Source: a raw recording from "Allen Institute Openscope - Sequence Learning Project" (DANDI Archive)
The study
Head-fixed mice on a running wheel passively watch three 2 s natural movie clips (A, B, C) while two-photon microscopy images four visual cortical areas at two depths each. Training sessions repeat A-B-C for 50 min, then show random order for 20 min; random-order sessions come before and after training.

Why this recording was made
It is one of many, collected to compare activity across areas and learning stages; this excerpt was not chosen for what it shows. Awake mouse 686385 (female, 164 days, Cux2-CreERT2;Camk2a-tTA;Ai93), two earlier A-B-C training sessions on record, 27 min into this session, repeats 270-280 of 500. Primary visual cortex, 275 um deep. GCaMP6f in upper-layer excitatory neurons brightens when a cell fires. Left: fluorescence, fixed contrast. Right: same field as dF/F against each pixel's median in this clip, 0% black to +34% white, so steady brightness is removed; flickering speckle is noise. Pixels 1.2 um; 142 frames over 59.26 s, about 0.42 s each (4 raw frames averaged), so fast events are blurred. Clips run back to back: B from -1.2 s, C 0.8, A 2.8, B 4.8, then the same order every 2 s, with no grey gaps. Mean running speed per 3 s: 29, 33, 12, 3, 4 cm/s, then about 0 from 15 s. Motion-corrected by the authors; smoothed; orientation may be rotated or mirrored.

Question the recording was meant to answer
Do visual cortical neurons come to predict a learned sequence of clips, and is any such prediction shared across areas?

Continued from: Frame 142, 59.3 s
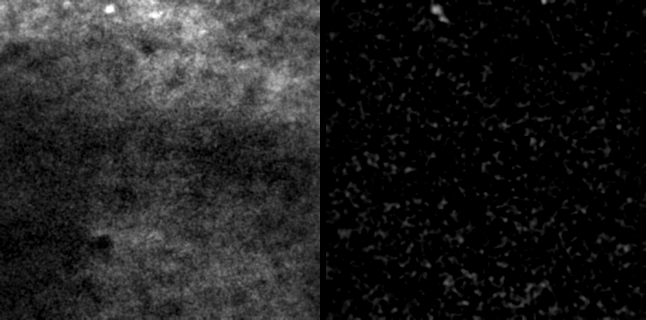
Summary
Upper-layer excitatory neurons in visual cortex combine visual drive with local recurrent input, inhibition and feedback; strong inhibition and narrow tuning typically keep few active. GCaMP6f reports bursts as calcium that rises within a frame and here falls to about a third per 0.42 s frame once firing stops. In this mouse genotype single spikes are often missed (PMC8060029), so dark cells may not be silent. Firing stayed sparse and passed between small sets of cells, running (0.0 s) or stationary (18.1 s). This turnover was partly ordered: several cells returned near their own clip phase, in mid-B (0.0, 5.9, 24.0 s), at B's end (12.6, 18.5, 24.8, 36.6 s) and late in C (14.3, 20.2, 32.4, 38.2, 44.6 s), skipping other passes. In mouse V1, repeated natural movies evoke precisely timed episodes of variable strength (PMC8397750). Compact activity was lowest at B's onset and 0.5 to 1 s into A, and highest 1 to 1.5 s into B. Diffuse signal rose in mid-to-late B on eight passes and only weakly on the ninth (54.2 s).

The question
The movie does not show prediction; it favours responses tied to clip content. A top cell fired across the A-to-B change at 10.9, 16.8 and 22.7 s, then was silent at 29.0 and 35.3 s. A late-B cell fired just before C on four passes; late-B drive or anticipation would fit. With fixed order these cannot be separated. In a random-order recording of the same field three days later, the matching mid-B cell fired 0.7 to 2 s into B after A and after grey, and the top cell fired around the end of A whether A, B or C followed, though also in C. Neither needs learned order. One area at one depth says nothing about sharing.

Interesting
1. Diffuse signal peaked 1 to 1.5 s into B (29.8–30.3, 42.0 s) after an early-B lull; chance is unlikely (p<0.001). It also rose in all eight B presentations in random order, so B's content, not its place in the sequence, probably drives it. Neuropil responses in V1 are more reliable than somatic ones (PMC5519560). Size varied fourfold between passes and was greater in brighter tissue, against screen light alone; no sideways movement accompanied it, but depth shifts are not excluded. Test with a blanked screen and a calcium-independent label.

2. A neuron at the vessel-shadow margin fired 1 to 1.4 s into B at 18.1, 42.0, 47.9 and 54.2 s, skipping five full B passes. It may prefer a mid-B feature, with gain varying between passes. Fairly sure. Track it across all 500 repeats, then show B's frames shuffled.

3. A top neuron stayed bright for about 2 s (56.7 to 58.8 s), suggesting repeated spiking with the mouse still; its site was quiet in every earlier A. Recurrent drive or an arousal change could sustain it. Sustained signal: fairly sure; cause: a guess. Compare with pupil size and record spikes simultaneously.

